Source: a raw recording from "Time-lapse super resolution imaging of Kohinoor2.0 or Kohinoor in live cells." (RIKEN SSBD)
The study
The authors image live cells with the photoswitchable green fluorescent protein Kohinoor or its engineered variant Kohinoor2.0, using SPoD-OnSPAN, a super-resolution method that reconstructs images from polarization-modulated exposures at about 1 W/cm2.

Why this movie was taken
It is one of eight short actin series comparing the two proteins, four cells each, chosen for similar expression of co-expressed mCherry. This live COS7 cell (African green monkey kidney line) expresses mCherry-P2A-LifeAct-Kohinoor2.0. Greyscale is reconstructed LifeAct-Kohinoor2.0 fluorescence on actin filaments; mCherry is not shown. No drug or stimulus is recorded. Each image was computed from 18 exposures taken in 6 s. The cell was imaged every 3 min, but the file holds only 5 selected frames, 1 h apart from 0 to 4 h according to the archive; no clock is printed. Single filaments cannot be reliably followed across the gaps. The field is 10.2 µm wide (0.02 µm per pixel), part of a cell. Contrast is fixed and shared by all eight series (gamma 0.55), without bleach or drift correction, so brightness changes can reflect bleaching or focus as well as actin.

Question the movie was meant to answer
How do the labelled actin network and its fluorescence signal compare from hour to hour during repeated super-resolution imaging?

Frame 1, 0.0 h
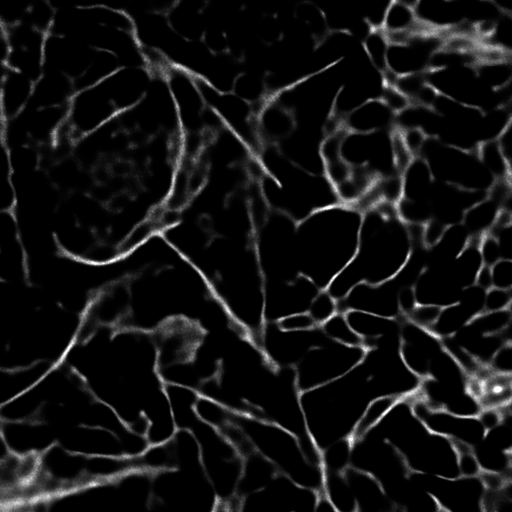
This COS7 cell holds its shape with actin filaments, which crosslinkers and myosin II gather into bundles and meshworks under the membrane. In cells generally, networks turn over at rates from seconds to hours or longer depending on their type, and some, stress fibres among them, keep their architecture while their filaments are replaced (PMC10638096). LifeAct, a short peptide, binds filaments reversibly and carries Kohinoor2.0 onto them, so signal reports labelled F-actin together with how much working fluorophore remains. Hourly frames ask whether the cell still maintains an organised network, and whether the probe still reports it, after many low-intensity imaging rounds.

At the start the network is intact and well labelled, with two textures. One half of the field is a branching mesh whose openings span roughly 0.3 to 1 µm; the other is sparser, crossed by long straight or arched bundles that converge at nodes. Thicker bands at two opposite corners resemble parts of stress fibres. The strands are probably mostly bundles, since a 7 nm filament lies far below the resolved width. A bright actin core, about 0.15 µm wide, sits inside an incomplete actin ring about 0.6 µm across; it could be podosome-like or actin around a vesicle. A small sheet-like patch may be dense meshwork. Neither can be identified from actin alone. Dark gaps may hold sparse actin that the reconstruction suppresses.

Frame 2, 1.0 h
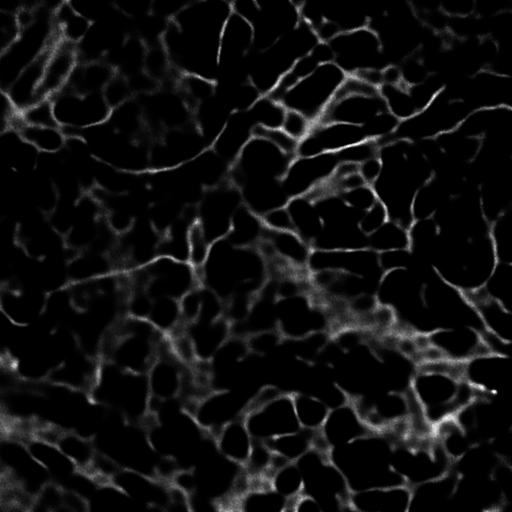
The cell has kept an organised actin network but almost none of its original layout, so its bundles and mesh have probably been taken down and rebuilt within the hour. That speed is plausible: small cortical stress fibres in other cultured cells have a half-life near 25 min, ranging from a few minutes to over 1.5 h (PMC7877910). The long bundles that converged at nodes and the sheet-like patch can no longer be recognised. New straight bundles, some several micrometres long, now meet in a dense cluster where mesh lay before. A hazy, dense band crosses the formerly meshy half, and finer mesh has appeared in part of the sparse half. In cells generally, cofilin severs old filaments, Arp2/3 and formins assemble new ones, and myosin II pulls them into bundles; that cycle probably operates here, though none of these proteins is labelled. The haze could be meshwork too fine to resolve. Cell movement, stage drift or a focus shift could also have brought different actin into view.

The core-and-ring structure is gone; a smaller spot within 0.1 µm of its place, at a strand tip, cannot be linked to it. Total signal has fallen by about a third although strands cover a similar area, yet many stay sharp, so LifeAct-Kohinoor2.0 still reports F-actin after an hour of imaging; bleaching and actin loss cannot be separated.

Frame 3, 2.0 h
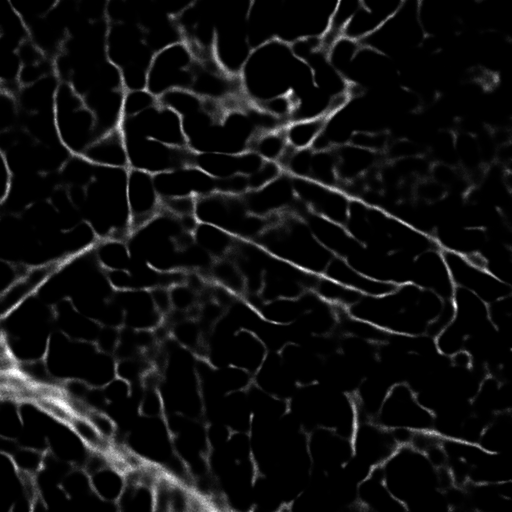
The cell now concentrates much of its actin signal, more than a third, in and beside a thick cable that covers about a seventh of the field, and the mesh has thinned on the side away from it. The cable, roughly 0.6 to 0.8 µm wide and made of several strands that split and rejoin, lies where only hazy bands ran an hour ago. It resembles a stress fibre, in which crosslinkers such as α-actinin and myosin II pull filaments into parallel, tension-bearing arrays. Nearby filaments may have been gathered into it; in other cells myosin II pulses can build thin stress fibres directly from cortical mesh (PMC7877910). An existing fibre could also have drifted sideways or come into focus.

Bundles several micrometres long run almost parallel through the former mesh and lie within about 20° of the cable, suggesting a broadly shared direction of tension. Above them, arched bundles and a small dense patch form a more irregular network. The polygonal mesh far from the cable has given way to short, separate strands, and strand coverage there has fallen by more than half, consistent with disassembly or loss of focus.

Signal in the cable is more than ten times that of the haze it replaced, so LifeAct-Kohinoor2.0 still has working fluorophore after two hours; this does not exclude bleaching, because dense actin concentrates the probe.

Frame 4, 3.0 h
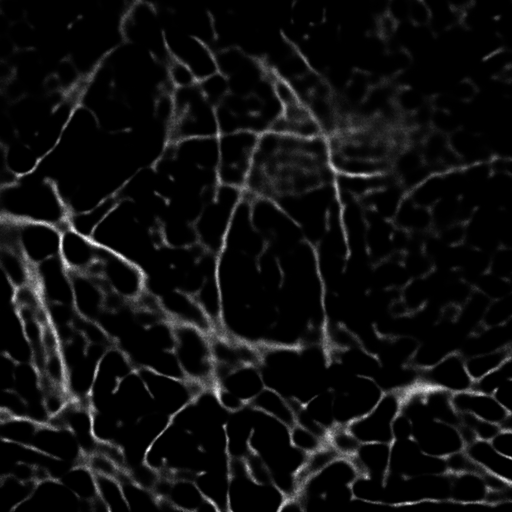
The cell has not kept the thick cable: within an hour that stress-fibre-like array is gone from the field, and the network now consists of thinner bundles and a node-rich mesh. Where the cable's actin went cannot be read from hourly frames. Near the cable's former place, a looser array about 3 µm long runs at a different angle, its strands separated by gaps. Loss of myosin II tension or crosslinking could let a cable splay and be disassembled, but cell movement or drift could also have carried it out of view.

The nearly parallel long bundles have also been replaced, by steeper ones that cross others, so any shared tension axis at 2 h did not last. A stout bundle entering from the field's edge bends and runs into the mesh, and is among the brightest structures left. Where short, separate strands lay, branching mesh now converges on broad, bright nodes, probably crosslinked junctions; beside it a wide area still holds only sparse strands. A faintly striped haze may be fine cortical meshwork or out-of-focus actin.

No structure of comparable size matches the cable's brightness, which dispersal or bleaching could explain, yet sharp strands show that LifeAct-Kohinoor2.0 still reports F-actin at three hours.

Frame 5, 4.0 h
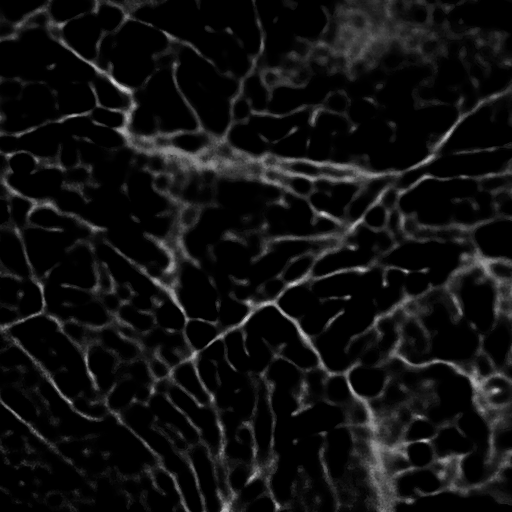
The cell has again gathered actin into a large multi-strand array, so the loss of the 2 h cable was not a lasting loss of its ability to bundle. A new band about 5 µm long, broad and hazy at one end, separates into parallel strands that rejoin as a single bundle. This resembles a stress fibre being assembled or splaying apart; one frame cannot say which. Elsewhere, long bundles meet at angular junctions, one of which leads into a second broad, hazy band, and one node gives rise to a fan of thin, roughly parallel strands, probably crosslinked and under myosin II tension. Mesh now fills much of the sparse area seen at 3 h, though movement or drift could have brought in different cortex.

An incomplete actin ring about 0.65 µm across surrounds a small core, much like the core-and-ring structure at 0 h and within 0.1 µm of its place in the field. It could be actin around a vesicle or a podosome-like structure.

The brightest bundles are dimmer than at 3 h, but total signal is almost unchanged because strands cover more of the field. Actin spread among thinner bundles therefore explains the dimming better than bleaching alone, though focus could contribute. LifeAct-Kohinoor2.0 still resolves an extensive F-actin network after four hours. Architecture changed hourly; organisation persisted.

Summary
A COS7 cell keeps its shape with actin filaments that assemble, are severed, and are gathered by crosslinkers and myosin II into bundles and mesh. LifeAct-Kohinoor2.0 binds these filaments reversibly, so its signal combines labelled F-actin with surviving fluorophore. At 0 h the cell had fine mesh beside long bundles converging on nodes. By 1 h that layout was unrecognisable, with new bundles clustered in the former mesh and a hazy band beside them. At 2 h the cell showed a stress-fibre-like cable 0.6 to 0.8 µm wide and nearly parallel bundles, with thin mesh on the far side. By 3 h the cable was gone, with a looser array near its former place and node-rich mesh elsewhere. At 4 h a new multi-strand array about 5 µm long lay elsewhere, with angular junctions and a fan of thin strands. The pattern fits continual remodelling, probably driven by turnover and contractility, but hourly gaps hide the mechanism, and drift, cell movement or focus could account for some changes.

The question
Partly answered. Successive frames of this cell resemble each other no more than frames of different cells do, while mesh, bundles and nodes are present in all five. Such loss of layout is not inevitable: in a sister Kohinoor2.0 cell an actin arc stays recognisable from 1 to 4 h. With the display gamma undone, total signal runs 100, 66, 78, 66 and 64% of the start: a drop in the first hour, then no steady decline. Three sister Kohinoor2.0 cells end at 68 to 132%, whereas two cells with original Kohinoor end at 10 to 13% with fragmented networks. Kohinoor2.0 therefore holds its signal far better in the cells compared. The movie cannot separate bleaching from actin content or focus, or show that imaging left the cell unharmed; LifeAct itself can alter stress-fibre dynamics (PMC6397297).

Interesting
First, an actin core inside an incomplete ring about 0.6 µm across appears at the same place in the field, to within 0.1 µm, at 0 and 4 h, although the surrounding network changed. At 1 h only a small spot lies there, almost as narrow as camera specks, and at 2 and 3 h nothing. It could be a podosome-like structure re-forming at one site, or coincidence, since a few equally good matches occur elsewhere; a reconstruction artefact is less likely because the ring joins nearby strands. Confidence in the recurrence is moderate; in its identity, low. The 3-min frames, raw exposures and cortactin or vinculin labelling would test this.

Second, the typical mesh opening stays near 0.6 to 0.7 µm while the layout changes, and three sister Kohinoor2.0 cells give about the same value. Crosslinking and tension might set mesh size independently of individual strands. Confidence is low, because the reconstruction can impose spacing, and openings appear to widen when the probe fades in a Kohinoor cell. Measure openings with and without blebbistatin or CK-666, and check with another super-resolution method.

Third, stress-fibre-like bands lie in the same region at 0 and 2 h, with a looser array there at 3 h, but their directions differ by roughly 30° or more. One unmoved fibre is therefore unlikely; a nearby adhesion might repeatedly anchor new bundles, or different fibres may pass through view. Confidence is low; image paxillin and myosin light chain in a wider field.

